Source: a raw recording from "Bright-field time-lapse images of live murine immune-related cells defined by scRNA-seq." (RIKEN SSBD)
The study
The depositors filmed single live mouse cells without labels, then isolated each with an automated cell picker and assigned its type by single-cell RNA sequencing. One set covers three cell lines (T cell, leukemia, hematopoietic progenitor), the other primary blood CD4+ T, CD8+ T and B cells.

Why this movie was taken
It is one of many recordings pairing a cell's appearance over time with its sequenced type; it was not chosen for a particular event. This cell was typed as the hematopoietic progenitor line; the three lines were apparently imaged as a mixture (inferred from the file name). No treatment, stimulus or control is recorded; medium, temperature and substrate are unknown. Single panel, greyscale bright field (Nikon Ti2-E, 20x), one focal plane; brightness is optical contrast and depends on focus, not a reporter. 30 frames, 1 min apart, 0 to 29 min. The field is 32 x 32 µm, enlarged 4x to 0.08 µm per pixel, so fine detail is limited. The crop appears re-centred on the cell in each frame (inferred), so travel cannot be measured and background objects may shift. Any other cell in view is of unknown type.

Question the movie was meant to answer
How do the outline, size and internal texture of this cell look over 29 min, and do they change?

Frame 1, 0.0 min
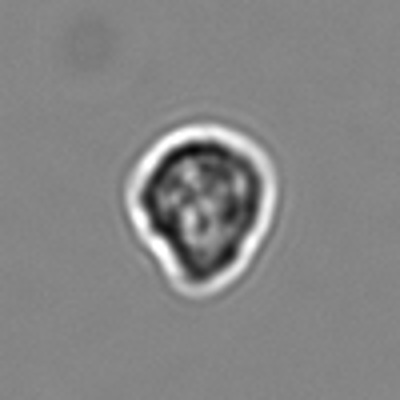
This hematopoietic progenitor-line cell is polarised and intact at the start, with a broad rounded body that tapers to a blunt protrusion. It measures roughly 10 by 12 µm, depending on where the edge is drawn within the bright halo. A cell under uniform cortical tension would round up, so the taper and the shallow indentation on one flank where it begins suggest that the actomyosin cortex is pulling or yielding unevenly. The protrusion could be a leading lamellipod or a trailing uropod, and one frame with no travel information cannot say which. Weak local adhesion could also hold this shape.

Progenitor lines of this kind usually grow in suspension or loosely attached, with a large nucleus filling most of a thin cytoplasm, and many remodel their cortex within minutes. Here the contrast comes from refractive index alone. The mottled interior probably mixes chromatin, nucleoli, mitochondria and vesicles, and no nuclear boundary can be traced with confidence. The sharp, continuous, refractile edge argues for an intact membrane, and there are no blebs or cleavage furrow to suggest apoptosis or cytokinesis.

With no stimulus recorded, the movie probes spontaneous behaviour: whether over 29 min the cell keeps this polarity, reorients it or rounds up, and whether its size and texture hold steady.

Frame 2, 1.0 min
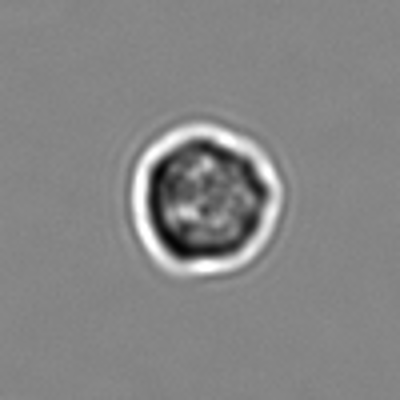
The cell has lost its taper within a minute. The blunt protrusion is gone, and the body is now a nearly round, slightly angular disc about 10 µm across, with one small pointed corner on a flank roughly a quarter-turn from the old tip. The likeliest cause is retraction: actin at the tip disassembles, or myosin-driven cortical tension draws it in, and the cytoplasm flows back into the body. That speed fits cortical remodelling in other blood cells and makes a firmly anchored tail less likely. The new corner may be a fresh protrusion or simply uneven cortex.

A loosely held cell could also have rolled so that the protrusion points along the optical axis, and the rearranged interior mottling fits either account. The outline encloses slightly less area, but a rounder cell may be taller, so this need not mean lost volume. The edge stays continuous and unblebbed, so the cell still looks intact.

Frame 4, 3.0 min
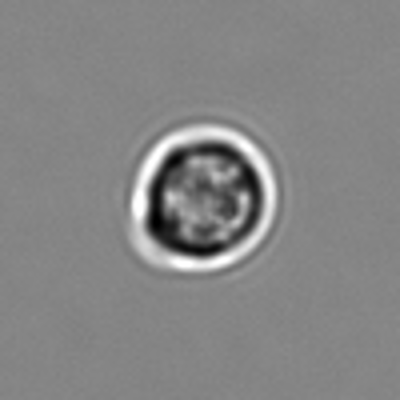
The cell is remodelling its edge at two sites: it takes back one bulge while pushing out another about a third of the way round. The pointed corner broadens into a blunt shoulder at 2 min and is gone by 3 min, so it was a short-lived deformation. Meanwhile, a small, low-contrast protrusion appears at 2 min, only about 20° from where the starting taper lay, with a dark patch at its base. By 3 min it is a smooth, shallow cap on an otherwise rounder body, about 25° further along the edge.

Its weak contrast suggests thin cytoplasm with few organelles. Actin polymerisation could push out such a lamella, or pressure could lift membrane from a weakened cortex as a small bleb; one-minute sampling cannot separate these. A single bleb would not imply apoptosis, and the body remains compact and refractile. The cap may have travelled along the cortex, or the whole cell may have turned with it. The interior changes from fairly smooth with discrete dark spots to coarser mottling, which rolling or a focus shift could produce. The cell has not settled on a stable polarity axis.

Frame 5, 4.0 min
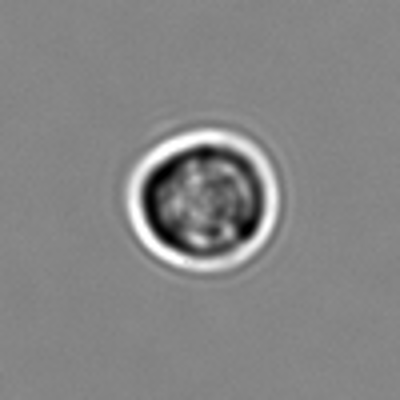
The cell turns in the image plane by about 50° within the minute and flattens its thin cap into the body. The interior mottling, the dark cytoplasm under the edge and the outline all match the previous minute best after a turn of that size, so the blunt bulge now seen further round is probably the patch that carried the cap. A loosely held cell could swivel this way.

The edge is now smooth and continuous, so the cap itself lasted only about two minutes. A bleb could do this: in other cells, blebs inflate over tens of seconds [PMC9337749], and the cortex that re-forms inside them draws them back over one to two minutes [PMC4632591]. A small lamella could also retract this fast. Because a bulge remains at the same patch, cytoplasm has probably filled the cap rather than the cap simply being withdrawn.

The overall outline stays about 11 to 12 µm across including the halo, so the cell has redistributed its contents without a clear change in size. A single small protrusion that resolves while the body stays refractile argues against progressive apoptotic blebbing.

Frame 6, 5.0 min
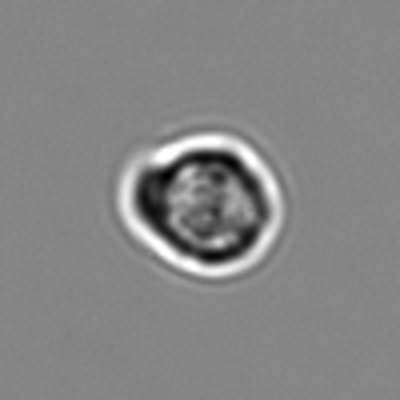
The cell is pushing out again at the blunt bulge it had at 4 min, which now forms a broad lobe set off from the body by a sharp notch on the flank that had flattened. The long axis grows to about 13 µm including the halo, while the width stays near 11.5 µm. The lobe is smooth and dark, and the mottled interior stops short of it, so it probably holds organelle-poor cytoplasm with the nucleus and granules left behind.

The notch suggests a stiffer or contracting cortex beside a yielding one. Pressure-driven flow into a bleb-like lobe fits this, though actin-driven extension could look similar. Two other flanks have also straightened, making the body more angular, as uneven cortical tension would.

The lobe stands where the bulge stood a minute ago and, allowing for the cell's turn of about 50° before that, on much the same patch of cortex as the 3 min cap. That patch may be becoming a preferred site. The edge remains refractile, with a single lobe, so the cell still looks intact.

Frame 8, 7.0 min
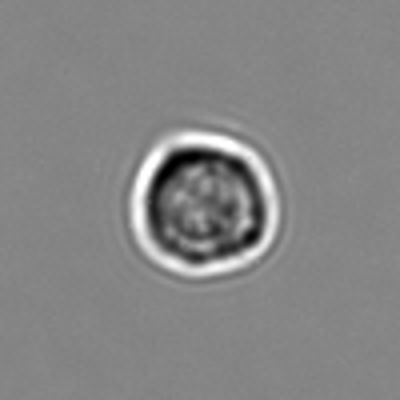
The cell absorbs its lobe in two steps. By 6 min the notch has filled and the mottled interior reaches further toward the lobe, yet the long axis is still about 13 µm including the halo. Cytoplasm and organelles have therefore probably flowed in and broadened the lobe's base before its tip withdrew. By 7 min the cell has shortened to nearly 12 µm in both directions, as expected if a recovering actomyosin cortex pulls the tip in.

The straight flanks and corners at 6 min soften into a rounder outline with only slight corners, suggesting that cortical tension has become more even. Organelle-poor cytoplasm still seems to lie under one shoulder beside the old lobe, as a thick dark crescent. That may be a remnant of the lobe or the result of rolling.

The site has not held a stable front, which weakens the earlier hint of a preferred protrusion site. The slightly smaller outline could reflect a taller cell rather than lost volume.

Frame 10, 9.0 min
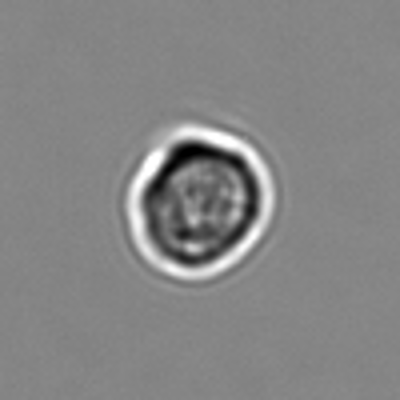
The cell holds nearly round for another minute, then pushes out again from the shoulder that kept the dark crescent of cytoplasm. At 8 min it is about 11.5 µm across including the halo and only slightly angular. By 9 min that shoulder has become a blunt bulge beside a flattened, slightly notched flank, and the cell is about 12.3 µm long and no wider than at 7 min. The crescent has thickened into the bulge while the mottled interior stays behind, so organelle-poor cytoplasm probably flows into a locally yielding cortex as the neighbouring cortex contracts. Actin-driven extension remains possible.

The edge over this shoulder looks blurred and weakly refractile from 8 min, perhaps because the protrusion began above or below the focal plane. The bulge lies about 50°, or 5 to 6 µm of edge, beyond the 5 min lobe. Since the cap of 2 min the protruding site has shifted round the cell in one direction by about 130°. The cell's own turn at 4 min accounts for some 50° of that; the rest could be further turning or a weak zone travelling along the cortex, because the interior cannot be matched reliably in these minutes. Neither gives a stable front. The unfragmented body argues against progressive apoptosis.

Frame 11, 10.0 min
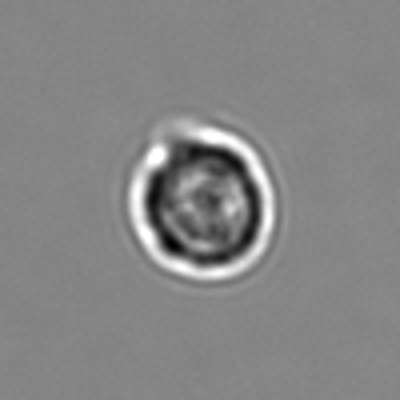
The cell draws most of its thick bulge back into a rounder body, while the same shoulder now carries a faint, thin-looking protrusion. The dark crescent of cytoplasm there has thinned and greyed, and the refractile rim breaks over about 3 µm, with a pale cap reaching slightly beyond it. The bulge's contents have probably flowed back or spread along the cortex, leaving a thin lamella or a small bleb that lies partly above or below the focal plane. That fits the blurred edge seen at this shoulder since 8 min.

The bright spot at one side of the gap sits near the earlier notch, so it may mark the neck where stiffer cortex meets yielding cortex. The gap need not be a membrane rupture, since the rest of the rim and the interior keep their contrast and the body stays about 11.5 to 12.5 µm across including the halo.

The mottled interior keeps roughly its arrangement from 9 min, so large rolling is unlikely over this minute and the change at the shoulder is probably real remodelling. A small dark pocket about a third of the way round the edge may be displaced cytoplasm. Repeated activity at this shoulder modestly strengthens the case for a locally weak cortex.

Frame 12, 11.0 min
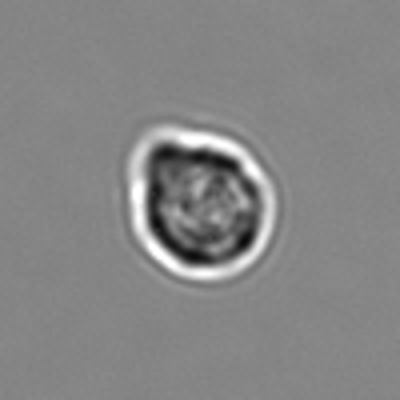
The cell fills the faint cap from 10 min and turns it into a blunt corner, stretching to about 13 µm along that axis including the halo while staying near 11.5 µm across. Dark cytoplasm now reaches the tip, and grey, weakly textured material occupies its base. The bright neck is gone and the flank beside it runs straight into the corner, so the opening has probably widened as cytoplasm flowed through. Caps and lobes at 4 and 6 min were also filled before being lost. Pressure-driven flow into a bleb fits, though actin could have pushed the edge.

The rim is continuous again, which supports reading the earlier gap as a thin or out-of-focus edge rather than a rupture. It remains softer at the corner, perhaps because that part is thinner or sits off the focal plane.

The neighbouring flank has flattened and carries a small notch, as uneven cortical contraction would produce. The small dark pocket of 10 min has dispersed or moved, so it was transient. Rolling could contribute, but reuse of this shoulder since 8 min favours a persistently yielding cortex there.

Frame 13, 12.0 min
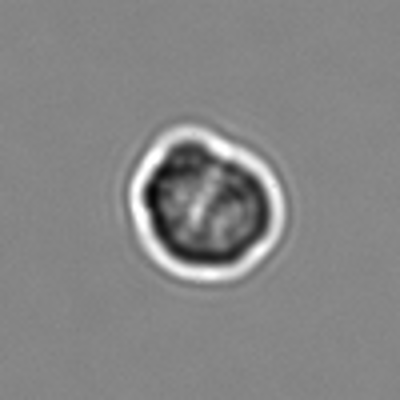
The cell reshapes its blunt corner into a rounded lobe about 3 µm wide. The rim dips on both sides and a dark band crosses the lobe's base, so cortex probably still constrains the neck while cytoplasm pushes into the lobe. Its grey, faintly textured interior suggests that small organelles may be entering, and its smooth dome fits a pressure-driven bleb better than the corner did, though actin could still support it.

The lobe sits roughly 2 to 3 µm along the edge from the old tip, toward the flank that was flattened. The yielding site may have shifted as the older edge regained cortex, as in blebs that travel around other cells, but slight rotation could do the same. That weakens the idea of one fixed weak patch.

A pale streak nearly 5 µm long now crosses the interior, possibly a nuclear fold or a focus effect. The cell measures about 12 to 13 µm including the halo, less elongated than before, with a continuous rim that argues against rupture.

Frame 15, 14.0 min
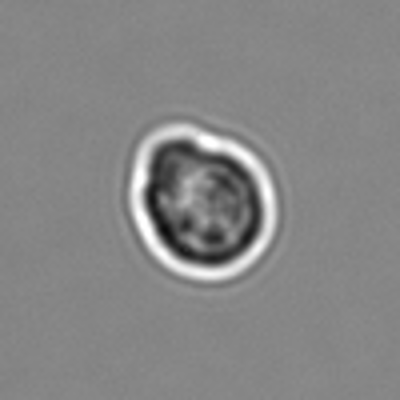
The cell keeps working the same lobe, first narrowing it and then refilling it on a wider base. By 13 min the lobe is a tapered tip with a soft rim, and the flanks beside it have straightened, as if contracting cortex squeezed its neck while the thin tip partly left focus. By 14 min it is a rounded dome about 5 µm across the base, with a sharp notch on one side and a slight one on the other. Smooth grey cytoplasm fills it, while coarse mottling mostly stays behind, which suggests pressure-driven flow through a widening neck. An actin-driven front could look similar.

The pale streak shortens at 13 min and softens into a patch by 14 min, near a dark patch that seems to keep roughly the same relative position. This partial continuity makes rolling a less likely explanation for the lobe's changes here. The cell is again elongated, about 13 µm including the halo, but remains intact. The lobe has now persisted across three frames, probably maintained by repeated reshaping.

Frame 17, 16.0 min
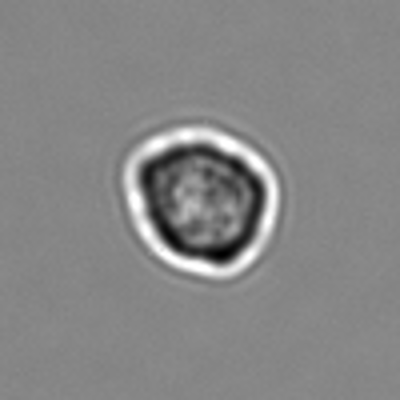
The cell absorbs most of the lobe it had kept since 12 min, and its edge deformation spreads around the periphery. At 15 min the lobe is a narrow corner with a soft rim and a dark band across its base, so neighbouring cortex is probably squeezing the neck while the thin tip partly leaves focus. By 16 min only a blunt corner remains, with a firm rim, as if the cortex there has reassembled and pushed cytoplasm back into the body. The interior mottling holds its arrangement with no more than a few degrees of turn from 15 to 16 min, so this is real edge remodelling rather than rolling.

Two faint shoulders present at 15 min, one on a side flank and one roughly opposite the lobe, sharpen into corners by 16 min. The opposite one holds a dark wedge of cytoplasm beside a shallow notch. Pressure may now be pushing at several weaker sites between contracting, straightened flanks, though actin could also push these corners.

The mottled interior is more central within a nearly continuous dark margin, perhaps partly from focus. The cell is still elongated, about 12.8 by 11.3 µm including the halo, with no clear size change or fragmentation. The favoured site has lost its lobe and is now only one of several corners.

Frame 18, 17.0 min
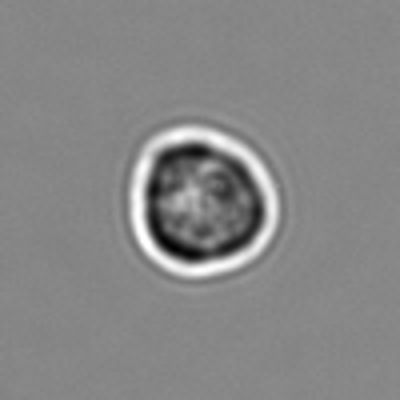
The cell turns by about 30° in the image plane while evening out its edge. The interior mottling matches 16 min well after a turn of that size, and the three blunted corners have moved the same way, so the whole cell has swivelled, in the same sense as at 4 min. It probably holds the substrate only loosely.

Allowing for that turn, the corners have still softened, the notch beside the dark wedge has nearly gone, and the long straight flank next to it now curves outward. Cortical tension has probably become more uniform, perhaps as actin and myosin reassemble at the yielding sites while contraction eases between them. The wedge is now a longer dark crescent centred about 3 to 4 µm further along the edge. The turn explains most of that shift, and the rest may be cytoplasm spreading beneath the cortex.

A pale arc around a dark patch stands out in the interior and could be nuclear structure, a vesicle or a focus effect. The cell stays about 12 µm across including the halo, with a continuous refractile rim and no clear loss of volume.

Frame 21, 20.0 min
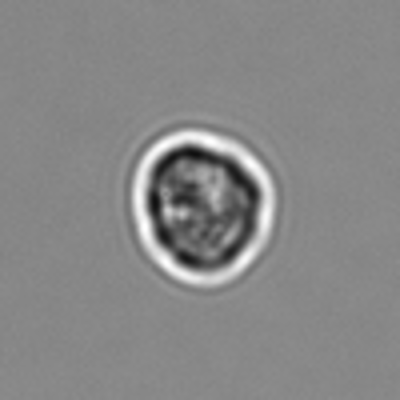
The cell deforms, smooths out and begins to deform again without pushing out a lobe, staying slightly elongated throughout. By 18 min it has lengthened to about 12.9 by 11.3 µm including the halo, with blunt corners at both ends. The flank over the dark crescent has straightened and the crescent has thinned, so contracting cortex there probably squeezed its cytoplasm along the edge. By 19 min the outline is smooth with an even dark margin, but still an oval of about 12.3 by 11.2 µm, as if tension had become more even without fully equalising. By 20 min the length and width have hardly changed; what is new is a shallow indentation beside a corner that holds a dark wedge, suggesting that tension is locally uneven again.

A dark spot and a pale patch roughly keep their places from 17 to 19 min, so large rolling is unlikely then and the edge changes are probably true cortical remodelling. The spot could be a nucleolus or organelle cluster. The finer, rearranged texture at 20 min leaves rolling or a focus shift possible for the last step. The continuous rim and nearly steady size still indicate an intact cell.

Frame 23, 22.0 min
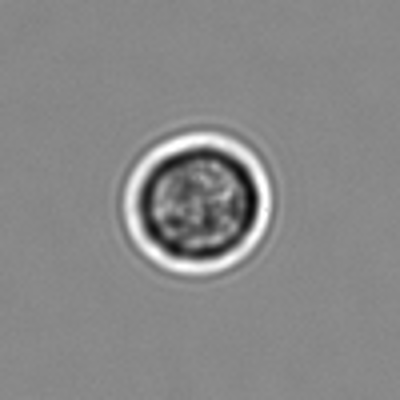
The cell evens out its cortical tension again, first losing the local corner and then its elongation. By 21 min the indentation beside the corner has filled and the dark wedge has spread into a smoother margin, while the opposite flank straightens. Contraction has therefore probably eased at the first site and risen across the cell. The long axis is still about 12.5 µm including the halo, and it shortens only by 22 min, leaving a nearly round cell about 11.5 µm across with an even dark margin.

A pale patch and the bright spots near the opposite flank keep their arrangement from 20 to 21 min, turned by only about 15°, so the first step is probably true cortical remodelling. By 22 min the central mottling is still partly recognisable but the outer interior has changed, so some rolling that tips the long axis toward the viewer could contribute to the second. The rounder cell covers about 5% less area, but may simply be taller. It is rounder than the smooth oval of 19 min, suggesting that deformation is repeated and reversible.

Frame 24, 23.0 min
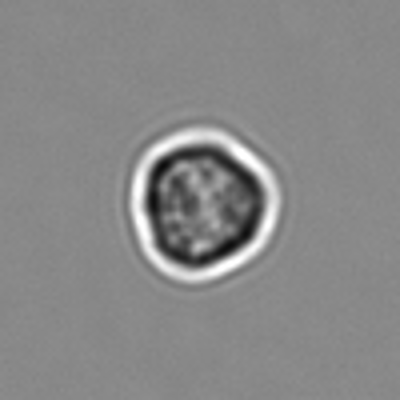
The cell has left its evenly tensed, round state within a minute and is deforming at several places around its edge at once. Three flanks have straightened, one of them dipping slightly inward, and blunt corners bulge between them. Actomyosin has probably contracted or stiffened along the flanks, pushing cytoplasm toward the more yielding cortex at the corners, although actin could also push the corners out. The rim is softer at the two corners bordering the indented flank, perhaps because the edge there is thinner or slightly out of focus. Neither corner has become a lobe with a neck.

The cell now spans about 12 to 12.5 µm including the halo and covers roughly 9% more area than at 22 min, despite the flattened flanks. So quick a change probably means that the cell has become lower and wider rather than gained volume, though one focal plane cannot show its height. The interior cannot be matched to the previous minute, so rolling may contribute. The multi-cornered outline resembles that at 16 min, which supports repeated, reversible cortical remodelling without a lasting front. The continuous rim still indicates an intact cell.

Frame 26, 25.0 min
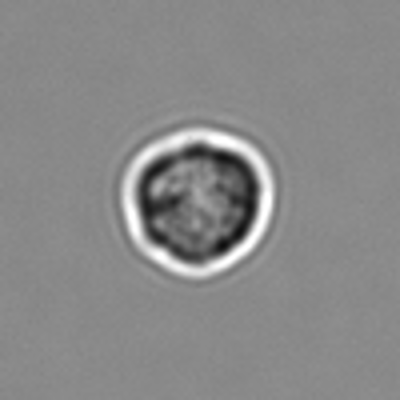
The cell keeps shifting cortical tension from place to place, easing one deformation and starting smaller ones elsewhere. By 24 min the indented flank from 23 min has curved outward and its bordering corners have softened, as expected if contraction there relaxed. Another flank stays straight, and by 25 min it dips slightly near a blunt corner. A small, dark, pointed bump about 2 µm wide also appears under the rim roughly opposite that corner, probably cytoplasm in a local cortical bulge or fold.

A dark wedge now reaches about 3 µm inward from one side, with a weaker dark patch opposite. It could be a nuclear indentation, dense cytoplasm or a focus effect. The outline is not pinched at these sites, so they give no good evidence of a cleavage furrow. The interior is also smoother and greyer, and rolling or defocus could contribute.

The cell remains about 12 to 12.5 µm across including the halo, with a continuous rim and no lobe, consistent with reversible remodelling of an intact cell.

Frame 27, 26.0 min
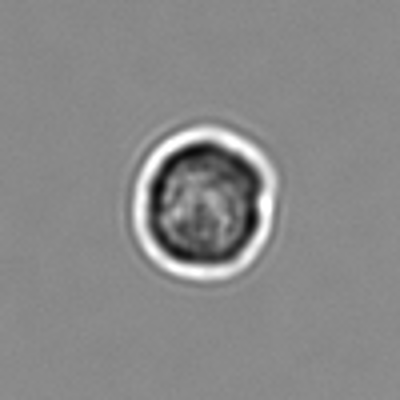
The cell has concentrated its uneven tension at one new site while the rest of its edge relaxes. A sharp notch about 1 to 2 µm wide, with a bright refractile spot, now cuts into one flank beside a small shoulder whose rim is softer. Cortex has probably contracted or stiffened at the notch and yielded next to it, letting cytoplasm push outward. The pairing resembles the bright neck and soft-edged cap at 10 min, so a small bleb may be starting, though a membrane fold or actin-driven bulge is possible.

Elsewhere, the flank that dipped at 25 min has rounded out, and the pointed bump has broadened. The interior mottling fits the previous minute only after an in-plane turn of about 50°, in the opposite sense to the turn at 17 min. The outline does not follow that turn, so the interior probably swivelled while the edge was being reshaped. The dark wedge has faded, so it was not a stable nuclear cleft in this view. The notch has no counterpart opposite, so it does not suggest a cleavage furrow. The intact cell spans about 11.5 by 12.5 µm including the halo, slightly narrower than before.

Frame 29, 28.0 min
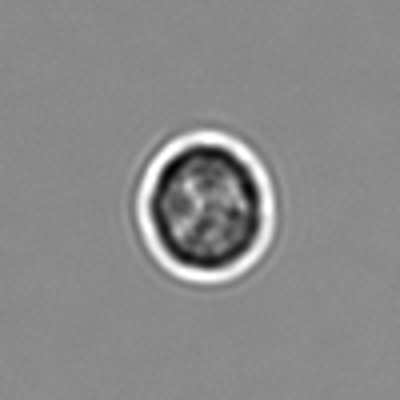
The cell turns about 25° in the image plane and does not develop the 26 min shoulder into a necked lobe; it then evens out its edge. By 27 min the interior mottling matches the previous minute well after that turn, again in the opposite sense to the one at 17 min. The sharp notch, now a faint bright dip, and the straight flank beyond it, now a shallow indentation, lie further round by about the same amount. So the dip is probably the old notch carried round as it opens, not a new site. The stretch of edge between the two bulges softly while the old shoulder flattens, as if the cortex there had regained tension.

By 28 min both dips are gone and the cell is a smooth oval of about 11 by 12.5 µm including the halo. Contraction has probably become more uniform, drawing the bulge in. The slimmer outline may mean a taller cell rather than lost volume.

The interior at 28 min is coarser, with a rounded dark patch that could be a nucleolus, vesicle or focus effect. It no longer matches 27 min better than chance, so rolling or a focus shift may contribute to this step. The rim remains continuous, supporting reversible remodelling.

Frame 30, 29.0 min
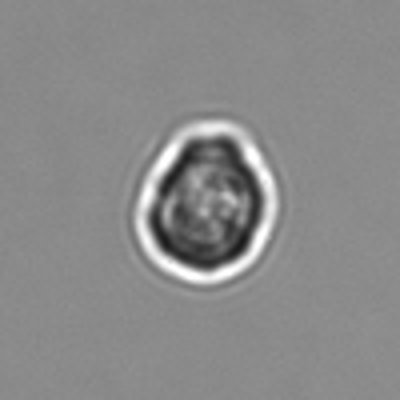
The cell breaks out of its smooth oval and pushes a blunt lobe, 4 to 5 µm wide, from one end of its long axis, reaching about 13 µm long while staying about 11 µm wide including the halo. The flanks beside the lobe have straightened, with bright spots on both sides of its base, so contracting cortex probably squeezes a neck while cytoplasm flows into a yielding end. The lobe's rim is softer, and it holds dark, smooth cytoplasm with one pale band, while the mottled interior stays behind as a rounded mass that may include the nucleus. This fits a pressure-driven bleb, though its flattened tip could also be an actin-driven front. The opposite end has become slightly pointed, and rearranged texture leaves some rolling possible.

The cell ends tapered, much as it began, but the rounding in between argues against one stable polarity. Over 29 min it has repeatedly remodelled its outline with no clear net size change, fragmentation or division.

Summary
This hematopoietic progenitor-line cell behaves as if it were a pressurised body inside a contractile actomyosin cortex that never settles. Where cortex probably contracts or stiffens, flanks straighten or notch; where it yields, cytoplasm probably flows out as a corner, cap or lobe, then returns as the cortex recovers. Actin-driven protrusion could contribute, and no label separates the two.

The cell starts tapered (0 min), is nearly round by 1 min, then raises a thin cap (2 to 3 min) and a smooth lobe (5 min) that is absorbed by 7 min. Through these first 9 min the protruding site shifts one way round the edge, by about 150° in all. From 8 to 15 min one shoulder stays active, producing a bulge, a faint cap at 10 min and a lobe at 12 to 15 min. Deformation then spreads to several corners (16 min), and the cell alternates between smooth outlines (19, 22 and 28 min) and uneven ones (18, 20, 23 and 26 min). It ends with a new blunt lobe (29 min). Some of the change is the whole cell swivelling: interior and edge turn together by about 50° at 4 min, 30° at 17 min and 25° the other way at 27 min.

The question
The movie answers partly. Outline is answered clearly: it changes within a minute and reversibly, from tapered (0 min) to round (1, 8 and 22 min) to lobed (14 and 29 min), with a continuous edge apart from a faint gap at 10 min. Size is answered partly: the cell stays about 11 to 13.5 µm across including the halo. Its outline area varies between about 101 and 116 µm², is smallest in some of the smoother, rounder states (8, 22 and 28 min), and shows no sustained growth or shrinkage; one focal plane cannot give height or volume. Texture is answered partly: the mottling stays mottled with no lasting trend in contrast, though it is smoothest at 24 to 25 min. Its pattern can be followed over some minutes, unturned (12 to 13, 15 to 16 and 17 to 18 min) or turned in the image plane (3 to 4, 16 to 17, 20 to 21 and 26 to 27 min). In many others it matches no better than chance, so rolling, focus or real reorganisation cannot be separated, and no nucleus can be traced. No division or fragmentation appears.

One cell cannot show what is typical of its type. Three other cells of this line in the collection also changed outline. One leukemia cell stayed round with a steady interior, so such changes are not forced by the imaging, but another leukemia cell was strongly protrusive, so they do not mark this cell type.

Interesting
1. The cell reuses one shoulder from 8 to 15 min, after which its lobe shrinks to a corner. This could mean a temporary weak patch of cortex, perhaps with poor membrane–cortex attachment; in other cells, reducing ezrin activity increases blebbing [PMC9337749]. Confidence is moderate: the interior barely turns from 9 to 10, 12 to 13 and 15 to 16 min, but cannot be matched at 11 to 12 min. Imaging labelled F-actin, myosin II and ezrin in three dimensions every few seconds would test it.

2. New lobes hold smooth cytoplasm while the mottled mass lags behind (5, 14 and 29 min), and notches often flank the base. This suggests pressure-driven blebbing with the nucleus and organelles held back. Confidence is moderate. Membrane and actin labels should show whether actin arrives after the membrane lifts; blebbistatin should suppress blebs, while Arp2/3 inhibition should suppress lamellae.

3. The protruding site moves one way round the edge from 0 to 9 min. Whole-cell turning accounts for about 50° of this at 3 to 4 min; the rest could be further turning or a weak zone travelling along the cortex. Confidence is high for the shift and low for its cause. A bead stuck to the membrane, or a nuclear dye, would separate the two.

4. The cell returns to a nearly round outline several times (1, 8, 22 and 24 min). This could reflect recurring cortical contraction and relaxation, but confidence is low: the intervals are irregular and few. Faster, longer recordings of many cells, with RhoA activity sensors and volume measurements, would show whether there is a rhythm.

